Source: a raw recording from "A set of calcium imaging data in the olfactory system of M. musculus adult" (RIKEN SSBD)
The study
Two-photon GCaMP imaging at several stages of the adult mouse olfactory system (sensory neuron cell bodies, their axon terminals in glomeruli, mitral/tufted cell dendrites and cell bodies), comparing activity during nasal airflow and during odors at several dilutions.

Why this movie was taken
It is one of a series of short scans of the dorsal olfactory bulb in an anesthetized mouse. GCaMP3 reports calcium in mitral/tufted cell dendrites in glomeruli. No odor is listed, sniff times are unknown, and no breathing trace is supplied; the airflow condition is not stated. Both panels show the same 509 x 64 µm strip, 0.66 µm per displayed pixel. Top (gray): fluorescence, fixed contrast, gamma 0.8, lightly smoothed. Bottom: dF/F against the whole-movie mean, 5 µm blur: black no change, red +12%, yellow +32%, white +60% or more, blue -10%, cyan -20%. The 120 frames are 0.069 s apart, 0.0 to 8.2 s. There is no motion or bleaching correction, so drift can appear as colour; any activity is included in the baseline; detector offset is not subtracted. Individual structures are not labelled.

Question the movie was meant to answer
Without a listed odor, does dendritic calcium signal change over time, and if so where and with what timing?

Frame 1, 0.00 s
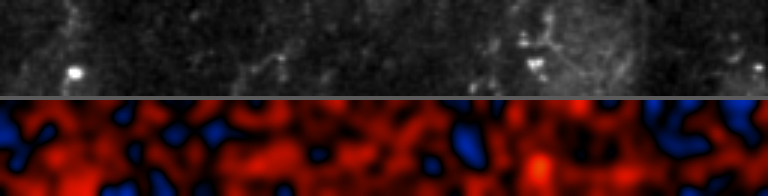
Mitral and tufted cells, the output neurons of the olfactory bulb, send tufted apical dendrites into glomeruli, where olfactory sensory axons expressing the same receptor converge and release glutamate. Depolarization opens calcium channels and NMDA receptors in the tuft, and GCaMP3 reports the calcium that enters, with rise and decay over hundreds of milliseconds, so it smooths over individual spikes. Periglomerular and short-axon cells limit this excitation. Even without odor, sensory neurons can fire spontaneously or respond to the mechanical force of airflow, which in other work drives breathing-locked activity in some glomeruli. This scan asks whether such signals appear here, and in which glomeruli.

The rounded, finely textured neuropil, at least 60 µm across, is probably one glomerulus filled with labelled dendrites. Thin branched processes and bright puncta beside it are probably dendrite segments or small cell parts; the dimmer tissue elsewhere has little labelled dendrite in focus.

At the start, no glomerulus is clearly active: the presumed glomerulus sits near or slightly above its movie mean, while weak patchy increases extend across dim tissue too. That spread suggests noise or not-yet-bleached fluorescence more than synaptic drive. The stronger spot at the puncta beside the glomerulus could be dendritic calcium or slight movement of a bright structure.

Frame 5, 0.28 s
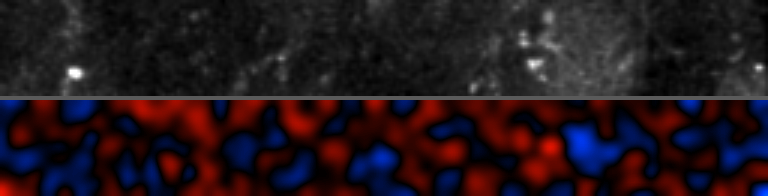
The presumed glomerulus shows no calcium rise over this quarter second. After the first frame its tuft neuropil averages within about 1% of its movie mean. A patch in its middle dips from 0.14 to 0.28 s, locally to about 10%, but the side nearest the puncta does not share the fall, and patches elsewhere reshuffle from frame to frame. Calcium clearance after earlier input, or inhibition by periglomerular cells, could lower part of a tuft, but a dip this local and brief is within the flicker.

The puncta beside the glomerulus stay about 4-6% above their mean without a clear rise and decay, so I would not call this dendritic firing. The tissue hardly moves sideways, by well under 1 µm, so a lateral shift is a poor explanation; a small difference in depth or not-yet-bleached fluorescence would raise them steadily.

The widespread slight excess at the start has mostly given way to a mixture around the mean, which supports noise or early fluorescence loss over a shared synaptic response.

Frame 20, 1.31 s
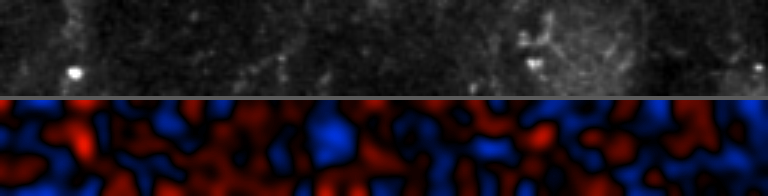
The mitral/tufted tufts make small shared swings around rest, with no strong excitatory response. The neuropil of the presumed glomerulus rises about 3-4% above its movie mean at 0.41-0.48 s, then averages 2-3% below it from 0.62 to 1.10 s, with only local patches near 10%. At 1.17-1.24 s it steps back up to about 2% above, mainly in its lower half, and is at its mean by 1.31 s. Dim tissue does not share the dip, so noise alone is a weaker explanation than before.

Mitral/tufted dendrites sharing this glomerulus would share weak sensory input, so a lull in that input, or periglomerular inhibition, could lower their calcium together, and a small pulse of input or of activity generated inside the glomerulus could raise it again.

A thin branch from the puncta into the neuropil stands out best during the dip, which suggests a small focus change. But the branch is just as distinct at 1.17-1.24 s, when the neuropil has already risen, so focus does not account for the whole swing. These upswings are too weak and few to establish a rhythm.

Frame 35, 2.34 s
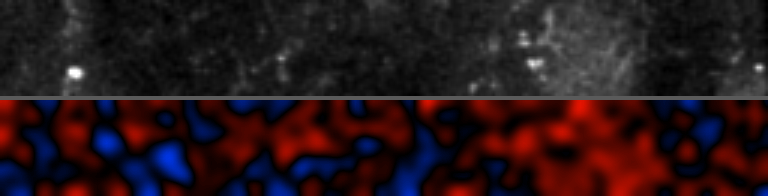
The tufts in the presumed glomerulus probably receive a wave of shared excitation late in this interval. Their neuropil rises about 3% at 1.52 s, is near its mean at 1.65 s, sits about 2% below it at 1.79 s, then climbs slowly through 2.21 s and reaches about 5% above the mean by 2.34 s, with nearly the whole glomerulus raised. This last rise is the broadest so far and largely follows the glomerulus, as expected if mitral/tufted dendrites share input from the same sensory axons and couple through gap junctions and glutamate spillover. The 1.79 s dip is less specific, because it spreads into dim tissue beside the glomerulus.

Bleaching cannot explain a later increase. Focus could, but the thin branch from the puncta is no sharper at 1.79 s, when the neuropil is low, than at 2.34 s, when it is brightest, so nothing here ties the rise to a focus change. Two upswings about 0.8 s apart might reflect recurring input, but they are too unequal and too few to establish a rhythm.

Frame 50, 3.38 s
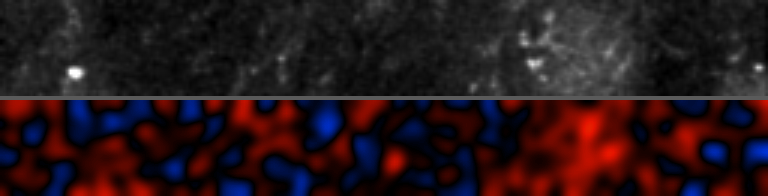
The mitral/tufted tufts complete one shared calcium rise and fall, then jump abruptly into another. The neuropil of the presumed glomerulus peaks about 7% above its mean at 2.41 s and decays with a half-time near 0.15 s, a time course GCaMP3 could report; it is at its mean by 2.69 s and about 4% below it at 2.96 s. It is still slightly low at 3.17 s, but one frame later, at 3.24 s, almost all of it is raised, averaging 6%, and it holds 6-7% through 3.38 s. Neighbouring dim tissue does not join.

A brief burst of glutamate, followed by calcium clearance and perhaps periglomerular inhibition, could produce each cycle. A bright spot in the far half of the tuft brightens about three times as strongly as its surroundings from 3.24 to 3.38 s, perhaps a dendritic swelling or thick dendrite with larger calcium entry.

The two peaks lie about 0.9 s apart. That hints at a recurring modulation, but anesthetized rodents usually breathe at 2-4 Hz [PMC7378796], so one response per breath would be faster than this. Focus remains a rival: the thin branch is distinct at 2.69-2.89 s and faint at 3.24-3.38 s, though visible at 2.48 s while the neuropil is high.

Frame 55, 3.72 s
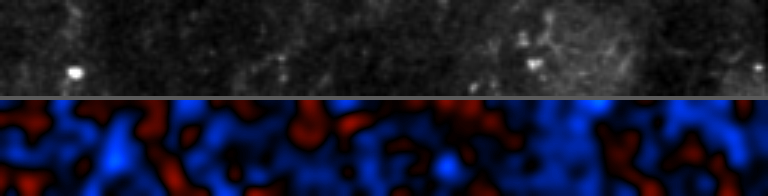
The mitral/tufted tufts lose the calcium rise that had held through 3.38 s. The increase falls to about 2-3% and breaks into patches within the presumed glomerulus at 3.45 and 3.51 s, and by 3.58 s most of the neuropil is slightly below its mean. By 3.72 s it averages about 3% below, and about 5% on the side nearest the puncta, while the far side remains near the mean.

Ending excitation, with calcium pumped out and perhaps periglomerular inhibition, would lower the tufts together. The fall from about 6% above to below the mean within 0.2 s is quick but not impossible for GCaMP3, which decays over roughly 0.2 s in beating heart cells [PMC4630588]. Dim tissue barely changes at 3.58 s and is only slightly low at 3.72 s, so field-wide dimming can add to the last part of the fall but does not cause the first.

The low phase returns about 0.8 s after the one centred near 2.96 s, so the modulation recurs with roughly the spacing of the two previous peaks.

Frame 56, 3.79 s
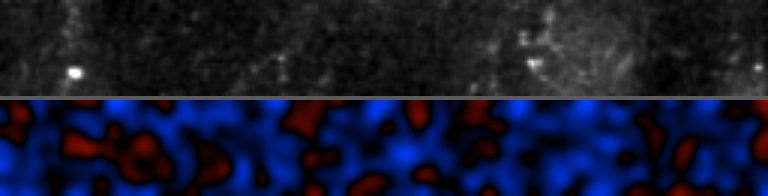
The mitral/tufted tufts remain in their low-calcium phase, which now extends over nearly the whole presumed glomerulus, averaging about 4% below its mean. The far side, near its mean at 3.72 s, has joined the rest, with no part clearly rising. Low excitatory drive would leave these dendrites with little calcium entry while pumps hold them near rest. The far side catching up could mean its calcium cleared more slowly, but a single 0.07 s step of this size is within the frame-to-frame flicker.

The low signal is not confined to the glomerulus: dim tissue is also below its mean, though only about half as far, and its patches have rearranged completely, as expected from noise where little labelled dendrite is in focus. The thin branch from the puncta is slightly easier to see than during the last rise, so a small focus shift remains a possible contributor alongside a real pause in dendritic activity.

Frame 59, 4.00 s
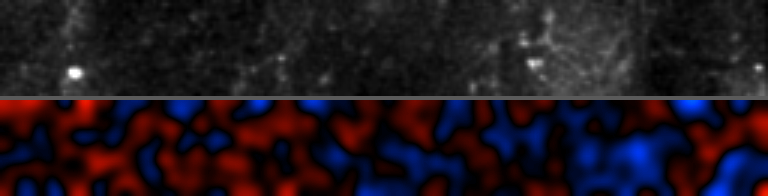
The mitral/tufted tufts recover part of their calcium signal without reaching a new shared rise. The presumed glomerulus lifts from about 4% below its movie mean at 3.79 s to about 1% below at 3.93 s, with a band of neuropil reaching the far side edging above the mean, and is still only 1-2% below at 4.00 s. A weak excitatory input could do this, but it is small enough that noise is as likely. The far side is low again at 4.00 s; a patch that appears and vanishes within a frame is probably flicker, and it weakens the idea that the far side simply clears calcium more slowly.

By 4.00 s much of the distant dim tissue has moved slightly above its mean while the glomerulus stays low, so a fall in brightness across the whole field does not explain the low phase. A pause in shared excitation, perhaps with periglomerular inhibition, fits somewhat better. Thin branches inside the neuropil remain visible, so a local focus shift is still possible.

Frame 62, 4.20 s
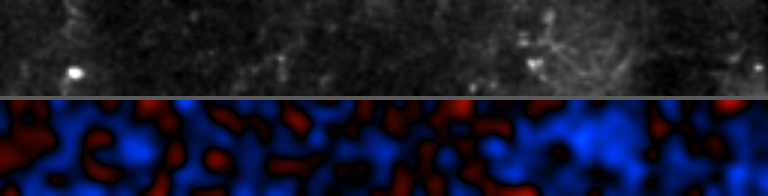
The mitral/tufted tufts sink back after their partial recovery and reach their lowest calcium so far. The neuropil of the presumed glomerulus averages about 2% below its movie mean at 4.07 s, 3-4% below at 4.13 s, and 5% below at 4.20 s, when nearly all of it is low and some patches approach 10%. The low phase has now lasted about 0.6 s, long enough for GCaMP3 to report a real lull. With little glutamate arriving, pumps would keep dendritic calcium near rest, and because the mean includes the earlier rises, "below mean" need not imply active inhibition.

No upswing above the mean has appeared about 0.8-0.9 s after the last one, so any modulation at that spacing has at least skipped or greatly weakened a cycle. Dim tissue is only about 1% low at 4.20 s, so field-wide dimming explains little of this deepening. The thin branches are still distinct, which leaves a focus shift possible.

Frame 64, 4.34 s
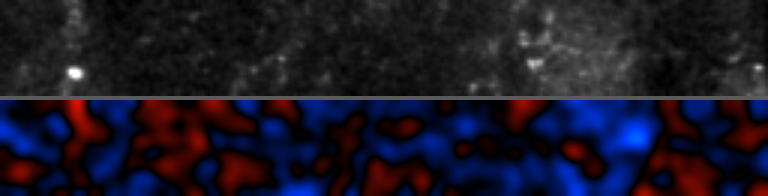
The mitral/tufted tufts remain in their low-calcium state, now about 0.75 s after it began, with no shared rise. The presumed glomerulus is still mostly below its mean at 4.27 and 4.34 s, while dim tissue on both sides returns to a mixture around the mean. The field-wide part of the 4.20 s drop was therefore brief, and the lasting low signal belongs more to the glomerulus. That fits a continued pause in the sensory input its dendrites share, with calcium held near rest.

At 4.34 s a small patch inside the glomerulus edges above its mean along the thin branch from the puncta, while the far border falls somewhat more than 10% below. One dendrite could be taking up calcium alone, but the patch lasts a single frame and the branch's visible course has changed since 4.20 s. A slight focus shift or noise is more likely, and the border spot could have the same cause.

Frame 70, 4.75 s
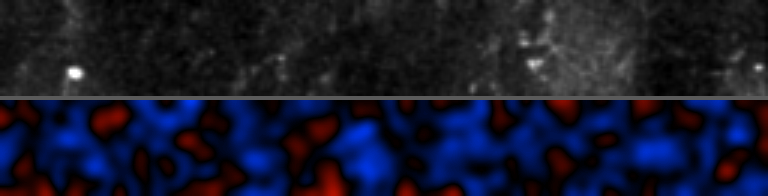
The mitral/tufted tufts gradually leave their low-calcium state without starting a clear new rise. The presumed glomerulus still averages about 4% below its mean at 4.41 s, with patches near 10%. The deficit shrinks and breaks up through 4.55 s, and from 4.62 s its neuropil is a patchy mixture 1-2% below the movie mean. By 4.75 s the glomerulus is no lower than the dim tissue, much of which has itself dropped below its mean, so the remaining deficit is not specific to these dendrites.

The lull therefore lasted about 1 s. Weak sensory input may be returning calcium toward its usual level, or periglomerular inhibition may be easing. A slow recovery suits GCaMP3 well. However, the thin branch from the puncta, distinct at 4.41-4.48 s, blurs into the neuropil by 4.75 s, so the recovery coincides with a possible focus shift. With no upswing above the mean 1.4 s after 3.38 s, a regular modulation near 0.9 s looks less likely, unless one cycle failed.

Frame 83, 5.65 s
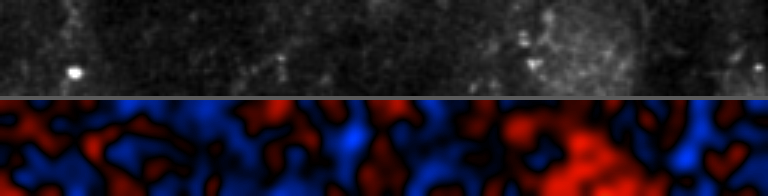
The mitral/tufted tufts make one modest shared calcium rise, fall, and then begin another. The presumed glomerulus goes from about 1% below its mean at 4.75 s to 2-3% above at 4.82 s and 4% above at 4.89 s, with most of its neuropil raised, and is still 2% above at 4.96 s before dropping below the mean at 5.03-5.10 s. Dim tissue rises only about 1%, so this brief upswing, about 0.2 s long, probably includes a real if weak response. It comes about 1.6 s after the rise centred near 3.3 s, close to twice the 0.9 s between the two before, as if one cycle had failed.

The neuropil is near or below its mean until 5.31 s, 1-2% above it from 5.37 to 5.58 s, and about 5% above at 5.65 s, most strongly in its lower half and locally about 12%. Tissue outside stays mixed or slightly low, so the rise is confined to this glomerulus, as a burst of glutamate there would produce; gap junctions and spillover could help spread it among the tufts.

The puncta hold their position, which argues against a sideways shift, while the thin branches are not consistently sharper or fainter as the signal changes, so focus is a weaker rival.

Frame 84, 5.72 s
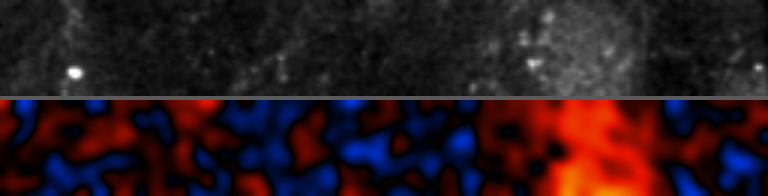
The mitral/tufted tufts show a strong shared calcium rise, the largest so far. In one 0.07 s step, the presumed glomerulus goes from about 5% to 12% above its mean on average, with nearly all of it raised and parts near 20% toward the strip's edge, while tissue farther away stays mixed around the mean. A near-synchronous burst of glutamate would do this, depolarizing many tufts at once and opening their calcium channels and NMDA receptors; gap junctions and spillover may help recruit the rest.

The speed suits GCaMP3, which rises faster than it decays. The glomerulus brightens in the raw fluorescence too, while the puncta hold their position and stay near their mean, so movement becomes a much weaker explanation. The puncta may belong to cells not sharing this input.

The source of the glutamate is not shown. It could be sensory axons driven by airflow or firing spontaneously, but tufted and mitral cells can also burst rhythmically in slices without any sensory input [PMC5776129], and in anesthetized rats blocking the olfactory nerve left most spontaneous bulb activity intact [PMC3166066].

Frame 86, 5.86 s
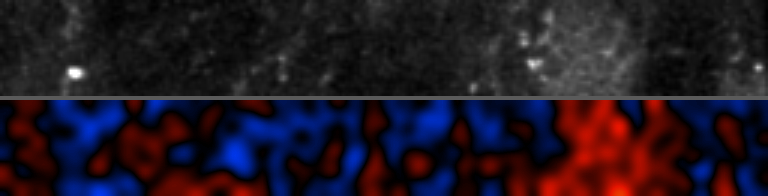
The mitral/tufted tufts hold their shared calcium rise for one more frame, then begin to come down. At 5.79 s the presumed glomerulus still averages 12% above its mean, locally near 20%, and by 5.86 s it has eased to about 6% but remains raised over most of its area. A brief glutamate burst that ends, leaving pumps and exchangers to clear the calcium, would give this short plateau and partial fall; periglomerular inhibition may help end the excitation.

Losing half the signal in one 0.07 s step is fast for GCaMP3, so frame-to-frame noise probably sharpens it. A dimming of the whole field does not: dim tissue is about 1% low on one side of the glomerulus and about 1% high on the other.

The strongest spot moves from the strip's edge at 5.72 s to mid-glomerulus at 5.79 s, which is more likely flicker than calcium spreading between tufts. Neuropil texture and puncta stay recognisable and in place while the neuropil is high, which weakens movement as the cause of the rise.

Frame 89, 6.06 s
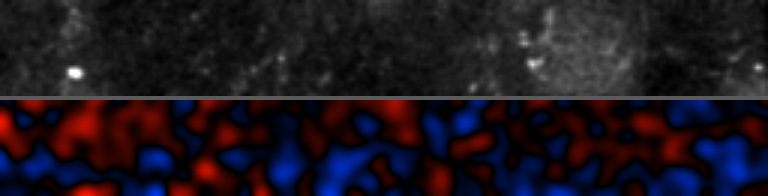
The mitral/tufted tufts end their strong shared calcium rise and return to their movie mean. The presumed glomerulus is still about 7% up over nearly all its area at 5.93 s, close to its level at 5.86 s, then falls to 1-2% at 5.99 s, when the side near the puncta dips slightly below its mean, and by 6.06 s only a weak mixture remains.

The clearly raised phase thus lasted about 0.3 s, as a brief glutamate burst followed by calcium extrusion might produce, perhaps helped by periglomerular inhibition. The whole decline from the 5.72-5.79 s plateau takes about 0.3 s, with a half-time near 0.15 s. That is within reach of GCaMP3, whose signal decays over roughly 0.2 s in beating heart cells [PMC4630588], so the overall decline needs no focus shift, although noise makes it step-like.

A patch just beyond the far border stays high through 5.99 s. Neighbouring processes could be active there, but noise in dim tissue is as likely.

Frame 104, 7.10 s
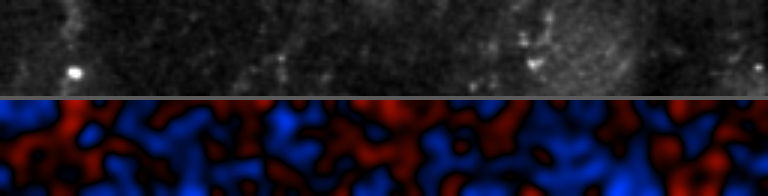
The mitral/tufted tufts fall back to a low-calcium state after their burst, then show only a weak, brief upswing. By 6.20 s the presumed glomerulus averages 2-3% below its mean, and it stays mostly low through 6.41 s. With the burst of glutamate over, pumps and exchangers would return dendritic calcium to rest; a baseline that includes the burst makes rest look low, and slow bleaching could add to this.

From 6.48 to 6.68 s the glomerulus averages 1-3% above its mean for four successive frames, strongest in its middle, where a band reaches about 12% at 6.62 s. By 6.82 s it is about 3% below again. This is too small to call a response on its own, but it comes about 0.9 s after the burst, as the burst followed the 4.89 s upswing by about 0.85 s, so a slow recurring drive that varies in strength is possible.

The signal dips again at 6.89 s, chiefly on the side near the puncta, and by 7.10 s the glomerulus is 2-3% down, most in its lower half.

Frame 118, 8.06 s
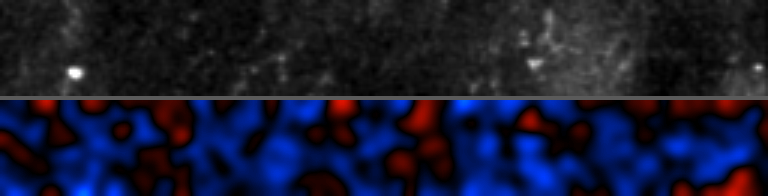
The mitral/tufted tufts stay near rest for another second, with no strong shared calcium rise by about 2.3 s after their burst. Part of the presumed glomerulus edges above its mean at 7.24 s while the side near the puncta stays slightly low. At 7.51-7.58 s the glomerulus averages just over 1% above its mean, with the bright spot in its far half again brightening most, and this is gone by 7.72 s. Weak input could depolarize some tufts, and the timing, about 0.9 s after the 6.48-6.68 s upswing, repeats an earlier spacing, but the size is within the flicker.

By 8.06 s most of the glomerulus is 2-3% low again, but so is much of the dim tissue, as at 7.44 and 7.72 s. Such a field-wide deficit probably reflects bleaching or slight focus drift, so it is poor evidence for periglomerular inhibition.

Labelled neuropil at the strip's far end rises to about 12% at 8.06 s, possibly a separate glomerulus receiving its own input, but one frame cannot establish that. The burst near 5.7 s remains the strongest response, with clear smaller ones near 2.4 and 3.3 s.

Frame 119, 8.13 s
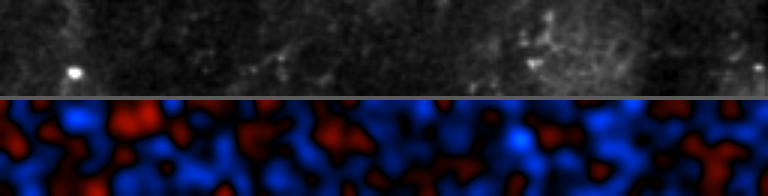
The mitral/tufted tufts remain near rest, with no new shared calcium rise about 2.4 s after their burst. Most of the presumed glomerulus is still below its mean, by about 3% on average and 5% on the far side, with only small, weak increases inside it. With little glutamate arriving, pumps would hold dendritic calcium low, although bleaching or slight focus drift may still lower the reading.

Dim tissue, widely low at 8.06 s, is now more mixed, and its largest changes lie well away from the glomerulus where little labelled dendrite is in focus, so they are probably noise. The glomerulus stays somewhat lower than its surroundings, but a single frame is weak evidence for a lull specific to its dendrites.

The increase in the neuropil at the strip's far end has largely gone, with a weaker patch now beside it. GCaMP3 would not normally clear a real transient in 0.07 s, so the separate glomerular input I suggested at 8.06 s was probably flicker.

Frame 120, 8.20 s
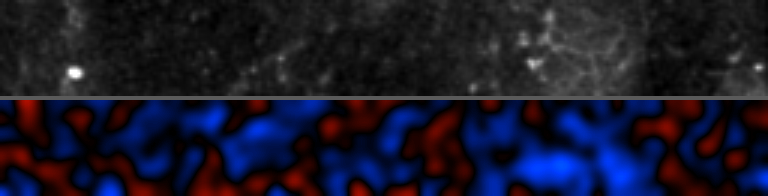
The mitral/tufted tufts end the movie in a low-calcium state. Almost all of the presumed glomerulus is now below its mean, by about 5% on average and 6-7% across its lower half, and the small increases seen inside it at 8.13 s are gone. Dim tissue stays a patchwork nearer the mean, so this deficit belongs more to the glomerulus than the field-wide one at 8.06 s. Weak drive, with pumps keeping calcium near rest, would explain it, but a single-step deepening is within the flicker. The thin branch seen early from the puncta has faded over the movie and another course stands out instead, so slow focus drift probably contributes to the late decline.

Over the whole scan, dendritic calcium does change without a listed odor in this glomerulus: a burst of about 12% at 5.72-5.79 s, clear smaller rises of about 7% at 2.41 and 3.24-3.38 s, and a weaker one at 4.89 s. The spacing is often near 0.9 s, with a gap of about 1.6 s where one cycle seems to fail. That hints at slow recurrence, but it is slower than the usual 2-4 Hz breathing of anesthetized rodents [PMC7378796], and without sniff times its drive stays unknown.

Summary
Olfactory sensory axons expressing the same receptor converge on one glomerulus, where their glutamate excites mitral/tufted cell tufts. Calcium enters the tufts, GCaMP3 reports it, and pumps and exchangers clear it; periglomerular inhibition is known to restrain this excitation.

The tufts in one presumed glomerulus started slightly above their movie mean and averaged 2-3% low from 0.62 to 1.10 s. Their signal rose about 7% at 2.41 s, jumped to 6-7% from 3.24 to 3.38 s, then stayed mostly low from 3.58 to about 4.75 s, lowest (about 5%) at 4.20 s. A brief rise of about 4% followed at 4.89 s. The strongest shared rise grew from 5.65 s, averaged about 12% at 5.72-5.79 s with parts near 20%, and had gone by 6.06 s. Weak signal followed, with faint upswings at 6.48-6.68 and 7.51-7.58 s, ending about 5% down at 8.20 s.

Brief shared glutamate release probably caused the rises. The low phases need only reduced drive and calcium clearance, though slow focus drift and bleaching may contribute late.

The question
The movie answers this largely. Calcium signal changes without a listed odor, and it does so in the presumed glomerulus. The rises at 2.41, 3.24-3.38 and 5.65-5.93 s each cover most of its neuropil and exceed anything in equally wide dim tissue; 4.89 s is weaker. Each fades with a half-time of roughly 0.1-0.15 s. Neither the puncta nor dim tissue shows a convincing transient.

Many upswings (2.4, 3.3, 4.9, 5.75, 6.6, 7.55 s) lie near 0.9 s apart, with one gap of about 1.6 s. This slow recurrence is suggestive, not established, in an 8 s scan. One response per breath is unlikely: anesthetized rodents breathe at 2-4 Hz [PMC7378796], and the tissue here jitters sideways, by less than 0.1 µm, at about 2.8 Hz, as in three similar scans, probably with breathing. Without sniff times, the movie cannot separate airflow-driven, spontaneous sensory and bulb-generated activity. Sideways movement is too small to make the rises; brief focus changes cannot be wholly excluded.

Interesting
1. The puncta beside the glomerulus stay near their slowly declining level during the 5.72 s burst. They may belong to cells outside this glomerular circuit, or be bright structures with little calcium response. Confidence is low to moderate. Filling single cells and imaging them during an odor that activates this glomerulus would test this.

2. A bright spot in the far half of the tuft brightens about three times as much as the neuropil at 3.24-3.38 s, and more than it at 5.72-5.79 s and 4.89 s. It may be a dendritic swelling or thick dendrite with larger calcium entry or less unlabelled tissue mixed in. Confidence is moderate that the spot is real, low on its cause. Imaging it faster, with a calcium-independent label, would separate these.

3. Upswings near 0.9 s apart, slower than breathing, could come from bursting inside the glomerulus: mitral and tufted cells burst rhythmically in slices [PMC5776129], and much spontaneous bulb activity survives olfactory nerve block in rats [PMC3166066]. Drive by every second or third breath could look similar. Confidence is low. Longer imaging of sensory terminals and tufts together with a breathing trace, before and after nasal block, would distinguish them.

